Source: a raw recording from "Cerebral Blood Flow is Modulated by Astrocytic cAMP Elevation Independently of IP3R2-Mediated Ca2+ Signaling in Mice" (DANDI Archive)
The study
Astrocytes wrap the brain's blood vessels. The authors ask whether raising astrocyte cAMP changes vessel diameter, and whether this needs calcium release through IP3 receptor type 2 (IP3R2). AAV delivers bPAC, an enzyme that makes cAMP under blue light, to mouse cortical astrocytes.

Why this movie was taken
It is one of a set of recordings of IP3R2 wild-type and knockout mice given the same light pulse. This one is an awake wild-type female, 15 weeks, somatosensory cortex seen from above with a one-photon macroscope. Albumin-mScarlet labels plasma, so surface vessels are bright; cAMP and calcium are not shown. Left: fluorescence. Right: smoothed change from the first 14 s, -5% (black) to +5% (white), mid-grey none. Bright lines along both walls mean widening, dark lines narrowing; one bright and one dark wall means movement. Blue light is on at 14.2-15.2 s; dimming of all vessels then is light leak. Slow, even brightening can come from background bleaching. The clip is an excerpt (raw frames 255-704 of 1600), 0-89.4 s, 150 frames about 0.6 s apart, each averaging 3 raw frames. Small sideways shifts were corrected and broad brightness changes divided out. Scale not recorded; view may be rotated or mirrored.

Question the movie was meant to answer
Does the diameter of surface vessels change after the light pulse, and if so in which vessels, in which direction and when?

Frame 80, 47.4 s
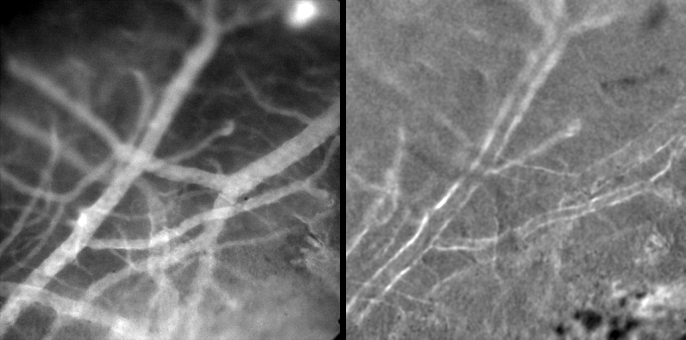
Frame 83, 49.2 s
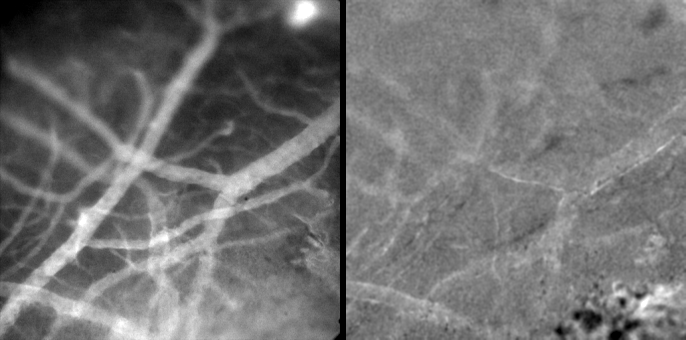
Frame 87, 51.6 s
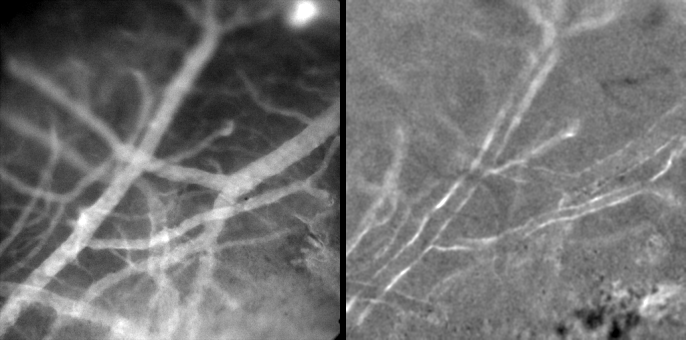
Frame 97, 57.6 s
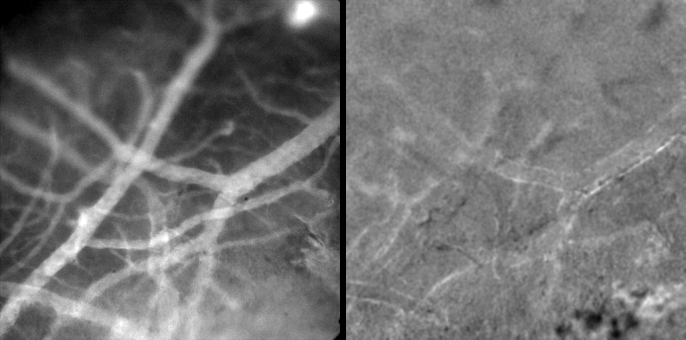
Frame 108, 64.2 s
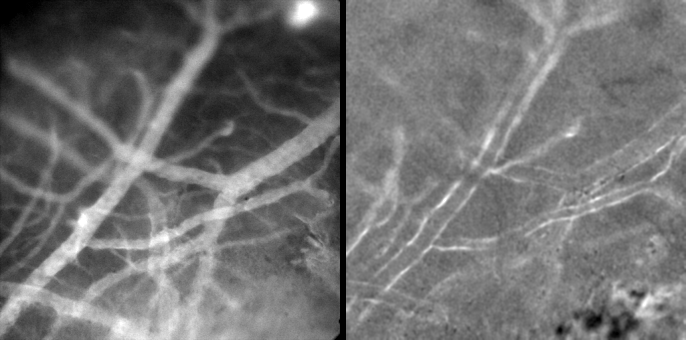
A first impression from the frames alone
A fine vessel segment goes dark at about 47 s and stays dark to the end, like a small-vessel stall. Frames: the change image shows no clear dark segment here at 43.2 or 45.6 s. A thin dark streak is present at 47.4 s and recurs in the same place in nearly every later sampled frame, through arterial peaks (55.8, 66.0 s) and troughs (58.2, 71.4 s). It has no clear bright partner, so simple displacement explains it poorly. Established: red cells exclude a plasma dye, so a segment packed with stationary red cells, or plugged by a leukocyte, looks dark, and capillary stalls lasting seconds to minutes are known in awake cortex. Inference: a stall or a lasting rise in local haematocrit began about 33 s after the light. The notes do not describe it. It bears on the question because flow distribution could change without a lasting change in artery diameter.

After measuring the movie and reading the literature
Small brain vessels suddenly dim and stay dim
In three of four normal-mouse recordings, one or two small brain vessels abruptly lost plasma glow and stayed dim to the end of the clip, as would happen if red cells filled them; whether blood flow stopped, and whether the light had anything to do with it, is untested.

What could not be tested comes first: no recording here measures blood flow, the raw 0.2 s frames and the rest of the 1600 were unavailable, and there is no control without light. So a stall, its cause and any link to cAMP remain untested.

The dimming itself is real. One fine vessel, running from a junction with a side vein to a rounded end, dropped at 41.4-42.0 s, six seconds earlier than the first reader thought. The middle lost 25% of its brightness above background with unchanged width; the bulb lost 18% and narrowed slightly, from 7.32 to 7.13 pixels. Neighbouring structures stayed within about 0.02 pixel, although the middle's fitted centre moved 0.4 pixel, so dimming was uneven across it. Narrowing is unlikely in the middle but cannot be excluded at the bulb, where blur could hide most of it.

Could processing have made it? Averaging three raw frames blurs onset to 0.6 s and would hide passing red cells. Dividing out broad brightness acts on larger scales than this vessel, and the drop is present in the left panel, which does not depend on the first-14-s reference. Excerpting means recovery after 89.4 s is unknown, and 'to the end' means the end of the clip. One-photon imaging mixes depths and dilutes contrast.

Red cells exclude the plasma label, so a larger red-cell share is the natural reading. A complete, stationary plug fits this segment less well: loss is partial, variation doubles, and the middle nearly recovers at 49.8 s. I put moving or intermittently moving red-cell-rich blood at 50% and a stall at 30%.

My earlier statement that no other movie shows this was wrong. Smaller, isolated, vessel-shaped dark steps occur in 397 at 18.0 and 25.8 s and in 396 at about 38 s, and a second in the main movie at 65.4 s. That is five events in three of four wild-type movies. The four others hold steady after the step, and three with measured contrast lost it all, which looks more like a stall than the original does. This weakens the idea of a special switching state, now 12%. The two knockout movies gave only unconfirmed candidates in blurred or moving fields, so genotype cannot be compared. All five events follow the light, but the pre-light period is too short to count against that by chance. Steps in general are not rare: the main movie's 414 fine-vessel patches held 5 dark steps, 4 on this segment, and 18 bright ones. Artery coupling was not above chance.

The nearest paper opened, PMC10495839, describes capillary stalls by two-photon imaging. What remains is that such lasting dimming can be picked up with a simple widefield plasma label. The source paper was not available; its record does not mention it.

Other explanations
1. True stall, red cells or a leukocyte plug, about 30% for this segment. For: abrupt, long, whole segment; three steadier look-alikes with total contrast loss. Against: partial loss, variation doubled, near-recovery at 49.8 s.
2. Narrowing or collapse, about 12%. If intensity follows lumen area, the middle's diameter would fall to 0.868 and its width by 0.53 px at 5 px blur or 0.12 px at 7 px blur; observed +0.02, so disfavoured in the middle unless blur is nearly the whole width. The bulb's -0.19 px matches narrowing at about 6-6.5 px blur (predicted -0.24 to -0.15), so it is NOT excluded there.
3. Motion, focus, bleaching, surface film or processing, about 5%. Against: step, vessel shape, seen in the left panel, stable neighbours.
4. Light or cAMP effect, about 3%. All five isolated events start after the light, but only 14 s precede it and the detectors could not test roughly the first 7-9 s, so timing is uninformative; no control without light.
5. Dural vessel: possible; would change location only.

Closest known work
NEAREST, opened in passages: PMC10495839, Bessel two-photon imaging of about 200 capillaries per volume; red-cell shadows stay in place during stalls, most under 8 s, some long; fewer during arterial dilation. Same: vessels with abruptly fixed dark content. Differs: single capillaries with shadows resolved. What is left as new here is only that vessel-shaped lasting dimming shows in widefield plasma-label recordings, and that one segment dims partly while still fluctuating.
PMC12340613, opened in passages: cortical capillary stalls, mostly one time point, some minutes, with oxygen drop; measures flux, which we lack.
PMC9270315, opened in passages: theory of several steady flow states and oscillations from red-cell splitting; no imaging.
PMC10487464, opened in passages: same laboratory's albumin-mScarlet macroscopy through thinned skull; arteriole diameter.
PMC9606131 and PMC12698288, opened in passages: the plasma label; no stalls in the passages found.
PMC8962364, not opened: capillary stalls after pericyte loss.

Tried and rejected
Onset at 47 s (it is 41.4 s). Displacement of the field. 'Absent from other movies': my own earlier claim, overturned by; the long-segment detector recovered only 1-12 of 24 planted copies. Artery coupling of the bulb: before, max |r| 0.37, p 0.21; after, 0.24, p 0.76. Side-to-side asymmetry in the receiving vein as proof of flow: gradual (best step frame 82) and upstream too. First loose detector: many false hits. Junction profile fit failed. 392 candidates at (302,155) and (140,304): edge of a broad moving structure and a slow ramp. 416 candidates cluster at frames 126-130, dark and bright together, as movement would give. Most bright steps follow larger vessels or their walls and were not pursued as stall releases.

